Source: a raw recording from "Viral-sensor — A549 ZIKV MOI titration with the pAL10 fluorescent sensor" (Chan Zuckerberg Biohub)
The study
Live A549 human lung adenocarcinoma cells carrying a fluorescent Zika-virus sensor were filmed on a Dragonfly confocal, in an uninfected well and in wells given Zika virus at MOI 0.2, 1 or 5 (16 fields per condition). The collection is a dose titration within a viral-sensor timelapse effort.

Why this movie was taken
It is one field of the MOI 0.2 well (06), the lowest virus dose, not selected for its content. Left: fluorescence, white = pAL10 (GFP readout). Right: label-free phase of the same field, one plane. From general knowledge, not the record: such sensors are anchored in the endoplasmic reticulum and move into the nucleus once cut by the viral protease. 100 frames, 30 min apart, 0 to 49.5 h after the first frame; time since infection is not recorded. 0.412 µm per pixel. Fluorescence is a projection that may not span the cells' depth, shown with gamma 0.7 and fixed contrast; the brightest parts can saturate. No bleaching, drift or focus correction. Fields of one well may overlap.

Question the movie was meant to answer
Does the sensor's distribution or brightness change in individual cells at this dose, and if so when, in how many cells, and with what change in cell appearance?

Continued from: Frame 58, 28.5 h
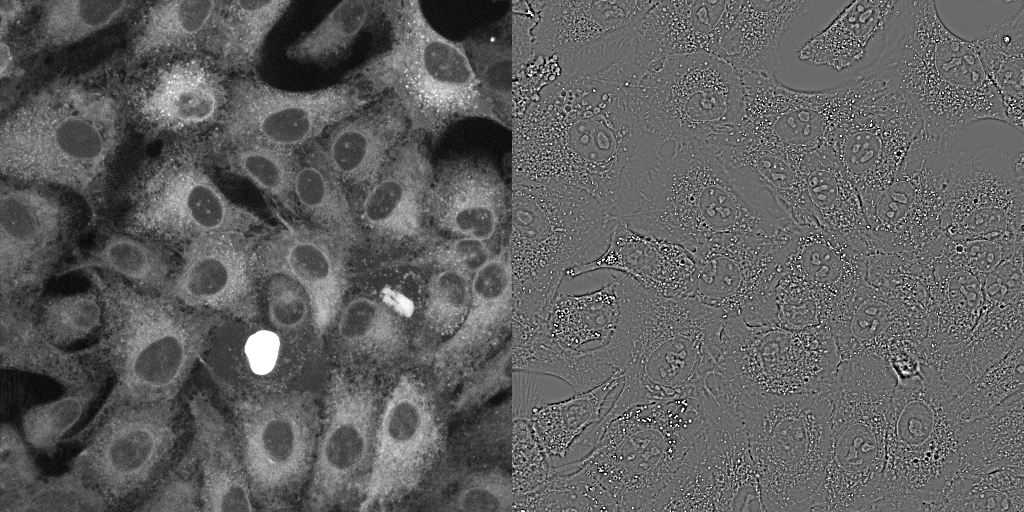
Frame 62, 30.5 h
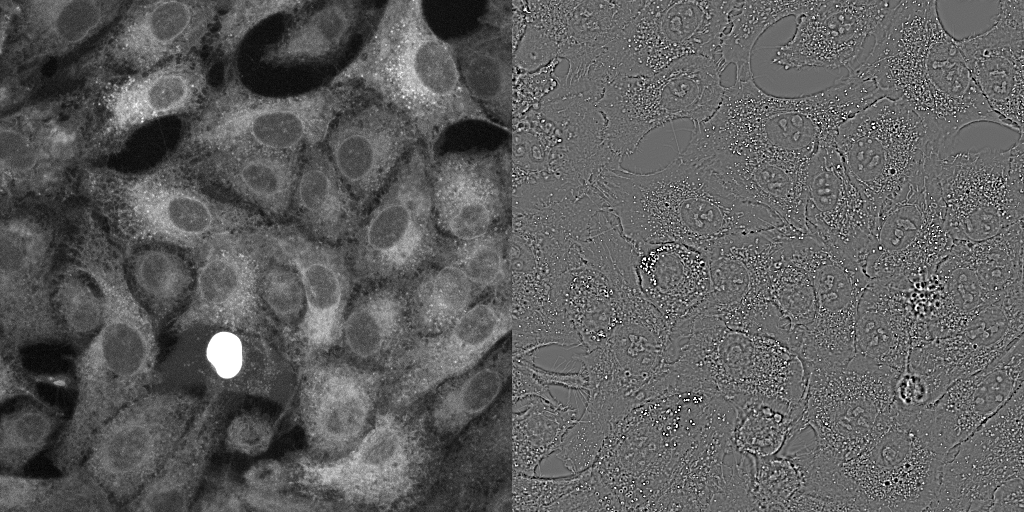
The second convert's lineage is now lost: its surviving daughter ruptures between 28.5 and 29 h, when its ragged GFP-bright nucleus disappears and a cluster of blebs takes its place. Soluble GFP probably escaped through a failing plasma membrane, as in its sister about 4 h earlier. Both sisters dying favours an inherited cause, most simply infection, over bad luck in one daughter, though their shared abnormal division remains a possible contributor. The blebs persist at 30.5 h beside the sister's remains.

The brightest convert still has a saturated nucleus and stays attached, and its dark cytoplasm spreads into a widening gap beside a neighbour. Sustained nuclear GFP therefore does not set a fixed time to death.

No new conversion is clear. At 30 h, in good focus, the possible third convert's nucleus is rimmed and darker than its cytoplasm, weakening that call; the patchy nucleus above the brightest convert hasn't brightened either. A cell below that convert shows a chromosome-like dark centre at 30 h and two compact bodies by 30.5 h, probably dividing normally.

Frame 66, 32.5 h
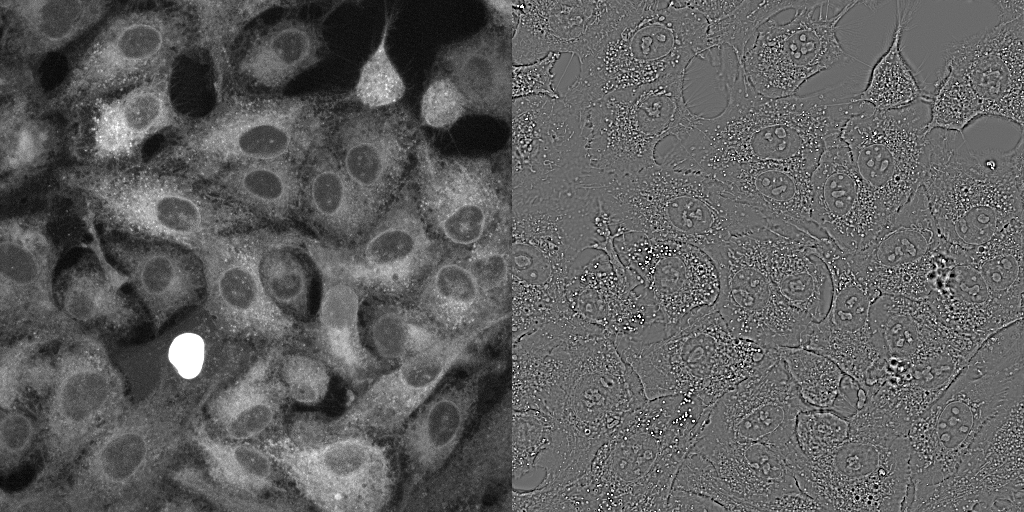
A third cell may now be starting to cleave pAL10. Up and to one side of the brightest convert, a cell with bright cytoplasm has a dark, rimmed nucleus at 30 h, only about 0.4 times as bright as the brighter parts of its cytoplasm. By 32 to 32.5 h that nucleus is uniformly pale, at about 0.7 to 0.85 times, and its rim is hard to see. Nuclei around it are dark and crisply rimmed at 32.5 h, so a field-wide focus shift doesn't explain it, though local height or overlap could. This is not the possible third convert flagged earlier: that compact bright cell lies farther away, and its nucleus is still rimmed and well below its cytoplasm at 32.5 h, so it has not converted.

The brightest convert keeps its saturated nucleus and stays attached. The two cells just above it have darker nuclei, weakening the patchy-nucleus concern there.

Division continues around it. The mitotic pair seen at 30.5 h re-spreads with dark nuclei by 32 h. Two more cells round at 32 h with irregular dark centres, probably chromosomes excluding ER, and become paired bodies by 32.5 h; one is the bright cell at the top. Their nuclei are not yet readable.

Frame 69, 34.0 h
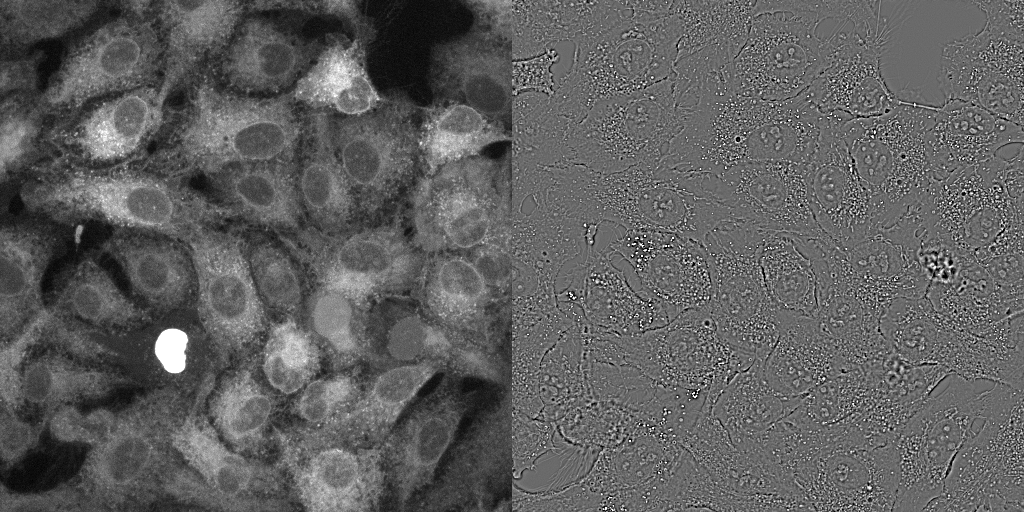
Viral protease is now probably active in two more cells, side by side. The third cell's nucleus, pale at 32.5 h, becomes a smooth, rimless disc brighter than most of its own cytoplasm by 33.5 to 34 h. Its neighbour's nucleus also loses its rim and stands out evenly from a darkening cytoplasm by 34 h. Surrounding nuclei are crisp and dark at 33.5 h, so focus alone is unlikely. Both converts are much dimmer than the first, perhaps because they express less sensor or are earlier in cleavage. They lie near the remains of the lineage that died and convert nearly 20 h after the first cells, which fits local spread, though slow primary infection is possible.

The brightest convert stays attached with a saturated nucleus, indented at 34 h, possibly by compression as before.

The mitotic pairs rebuild rimmed, darker nuclei by 33.5 to 34 h, again without trapping GFP. By the left opening, a branched process withdraws, leaving a fragment, while a cell lower down retracts with blunt lobes and fibres, its fate undecided.

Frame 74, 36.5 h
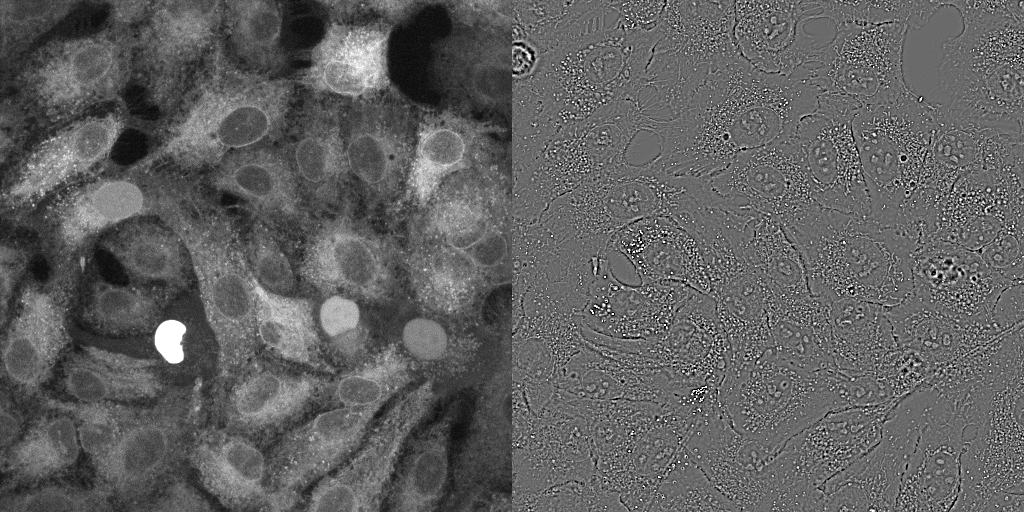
A new cell switches on viral protease. In the elongated cell above the left opening, the nucleus is dark and rimmed at 34 h, pales at 34.5 to 35 h, and by 36 to 36.5 h is a smooth disc as bright as or brighter than its cytoplasm. Nearby nuclei stay dark and rimmed, so focus doesn't explain it. Nuclear GFP thus becomes obvious within about 2 h, while the cell pulls in its long tail but doesn't round up.

The two side-by-side converts strengthen too, their nuclei brightening and standing out more sharply by 36 to 36.5 h. This late cluster fits a second round of infection, though the virus source can't be seen.

The brightest convert stays attached, its saturated nucleus now deeply notched. The notch persists and faces its own dark cytoplasm, weakening the compression idea. In most Zika-infected A549 cells, viral replication vesicles cluster on one side of the nucleus (PMC13288479), so pressure from such a cluster is possible, but nothing here marks it.

The lower cell that was retracting at 34 h turns out to be dividing: it is compact at 34.5 h, and two small, rimmed nuclei without trapped GFP lie there by 36 h. At the upper left edge, a ragged cell rounds by 36.5 h: mitosis or death, undecided.

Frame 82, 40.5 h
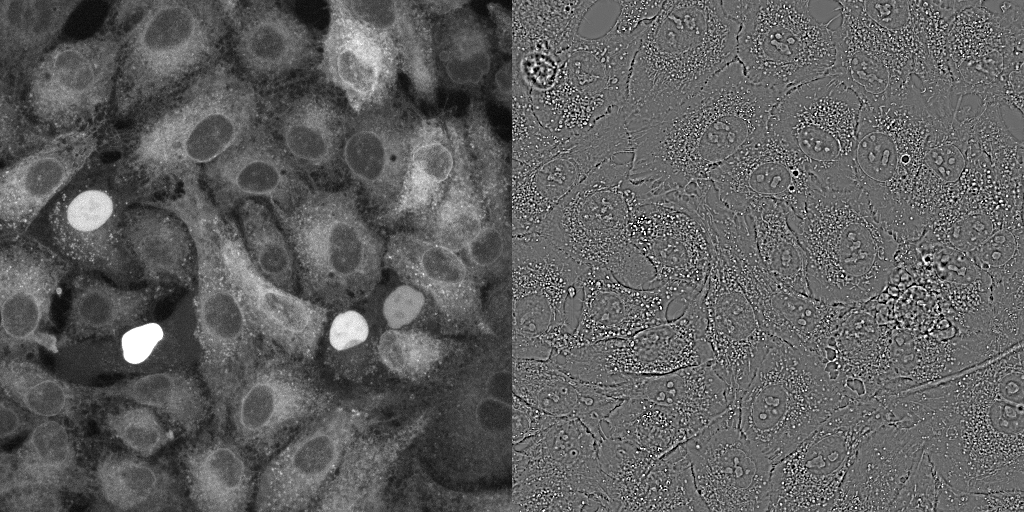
Cleavage now runs nearly to exhaustion of visible ER sensor in the newest convert, the elongated cell above the left opening. Its nucleus brightens steadily from 36.5 to 40.5 h while its reticular pAL10 fades to scattered specks in dark cytoplasm. This gain and loss together fit GFP moving from ER to nucleus, and the cell stays spread, as the brightest convert did. The brighter of the side-by-side pair also gains nuclear GFP.

The dimmer one is probably becoming cytopathic: between 40 and 40.5 h, bubble-like vacuoles or blebs erupt around it, beyond the old remains, and its nucleus dents. That nucleus still holds GFP, so rupture isn't evident. Some blebs lie close to its partner, so ownership is uncertain.

The brightest convert's notch fills in by 38.5 h, so it was reversible, which weakens the viral-factory suggestion. The rounded upper-left cell stays round for 4 h without dividing, favouring death or detachment over mitosis. No new conversion is clear.

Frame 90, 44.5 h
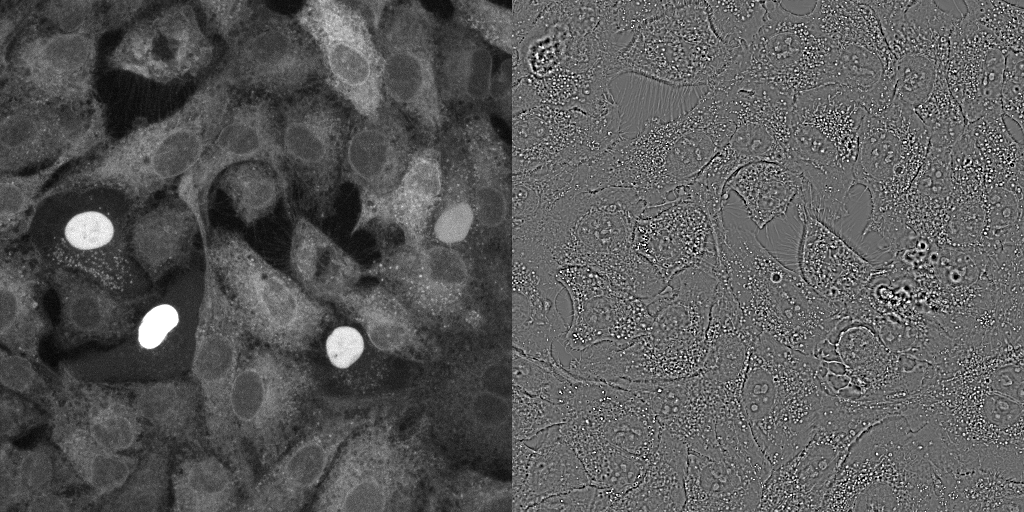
Infection probably now kills one cell and shows itself in another. The dimmer of the side-by-side converts ruptures between 40.5 and 41 h: its GFP-filled nucleus vanishes within one frame, leaving blebs beside the old remains. Escape of soluble GFP fits, and this death comes only about 7 h after clear nuclear GFP. Its partner keeps a bright, rounded nucleus, but its ER signal has dwindled to specks. Large bubble-like compartments surround that cell from about 41 to 41.5 h and are still there at 44.5 h, so this probable early cytopathic stage can last hours without rupture.

Just above these remains, a new convert appears: a pale nucleus with a fading rim at 42 to 42.5 h clearly outshines its cytoplasm by 43.5 to 44.5 h. Its position again fits local spread. The first convert and the elongated one stay attached with intact, saturated or nearly saturated nuclei.

Gaps open for other reasons. A spindle-shaped cell releases its tail by 44 h and compacts without nuclear GFP. Two large cells pull in by 44.5 h, leaving retraction fibres and dark chromosome-like centres, probably entering mitosis.

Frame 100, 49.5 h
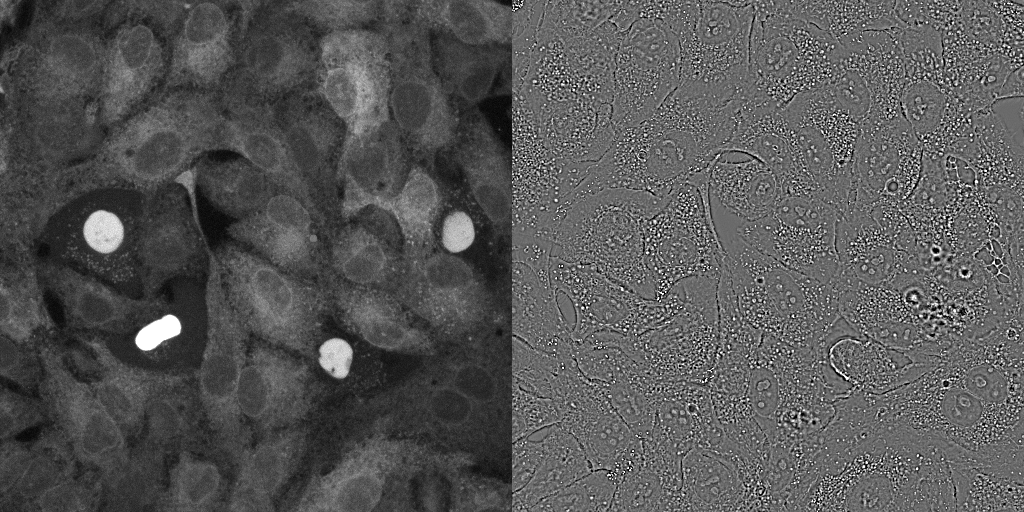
Viral protease activity completes the switch in the newest convert. Its nucleus brightens strongly by 48 h while the ER signal around it fades to specks. A honeycomb of bubble-like vacuoles appears beside it by about 47 h and persists at 49.5 h, so it is probably turning cytopathic within about 5 h of its first pale nucleus. The surviving side-by-side convert is also strained: its nucleus dents and acquires dark, GFP-poor pockets, but has not ruptured. The first convert stays attached more than 34 h after conversion, its nucleus waisted from 46 h. The elongated one looks stable.

Both large cells suspected of mitosis divide by 45.5 h, rebuild dark, rimmed nuclei and spread, largely closing the gaps. The rounded upper-left cell, which has no pAL10 signal of its own to report its infection state, drifts over the sheet to the upper edge of the field by 49 h and is out of view at 49.5 h, as a loosely attached or detached cell would.

Overall, six cells converted independently: two by about 15 h, then four between roughly 32 and 44 h, probably mostly by spread. Three cells died, including both daughters of one convert; four GFP-bright nuclei remain.

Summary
These A549 cells report Zika protease by moving GFP. Uncut pAL10 marks the ER and nuclear rim, and cleavage probably frees GFP to collect in the nucleus. For about 13 h the cells crawled, divided repeatedly and filled gaps with mostly dark nuclei. Two cells converted by about 15 h. The first went from pale to display-saturated in roughly 3 h, lost most reticular pAL10 by 22.5 h, and remained attached at 49.5 h. The second was ringed by vacuoles at 17.5 h and divided at 18.5 to 20.5 h. Both daughters regained bright nuclei, then probably ruptured at about 25 and 29 h, the first after hours of vacuolation. Four more cells converted between about 32 and 44.5 h: a side-by-side pair, an elongated cell, and one near the earlier remains. One of the pair died by 41 h. Unconverted cells continued dividing without trapping GFP in their nuclei, and the sheet became nearly confluent. Four GFP-bright nuclei remained at the end.

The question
Partly answered. The sensor clearly redistributes: six cells converted independently among several dozen, two by about 15 h and four from about 32 to 44.5 h. Nuclear brightening and ER loss within the same cells are clear at 15, 24 and 49.5 h; at 32.5 h the third convert is only pale. Two uninfected fields showed no GFP-filled nuclei over the same 49.5 h, which supports a viral cause, and an MOI 1 field had them by about 18 h. Appearance changed variably: dark, smooth or speckled cytoplasm, vacuoles near several converts, and three deaths, but no consistent rounding before conversion. Saturation hides the full gain. The general dimming after about 40 h also occurs in uninfected cells, so it isn't a viral effect; bleaching is possible. One field, with unknown infection time, cannot give the well's infected fraction or prove that infection caused each death.

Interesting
Survival differs greatly after similar nuclear GFP: death came after about 7 to 14 h in three cells, but not within 34 h in the first convert. I am confident of the difference, not its cause. Viral load or innate signalling could differ; add a death dye and an interferon reporter, then stain viral RNA.

An infected cell divided, one daughter's GFP reassembled in separate lobes before consolidating, and both daughters later died. The division is clear; viral disturbance of mitosis is a guess from one cell, though Zika-infected neural progenitors show lagging chromosomes, micronuclei and death of progeny after division (PMC5180086). Chromosome and lamina markers in many infected and uninfected divisions would test it.

Three of four late converts lay near the dead lineage's remains. The third began paling only about 3 h after the second sister ruptured, probably too soon for virus released then to enter and make protease: in Vero cells Zika RNA was not detectable until 8 h after exposure (PMC5915449). Living converts, or the sister that died at 25 h, may therefore have spread virus earlier, though slow primary infection remains possible. Adding neutralising antibody after entry, with spatial statistics across fields, would separate these.

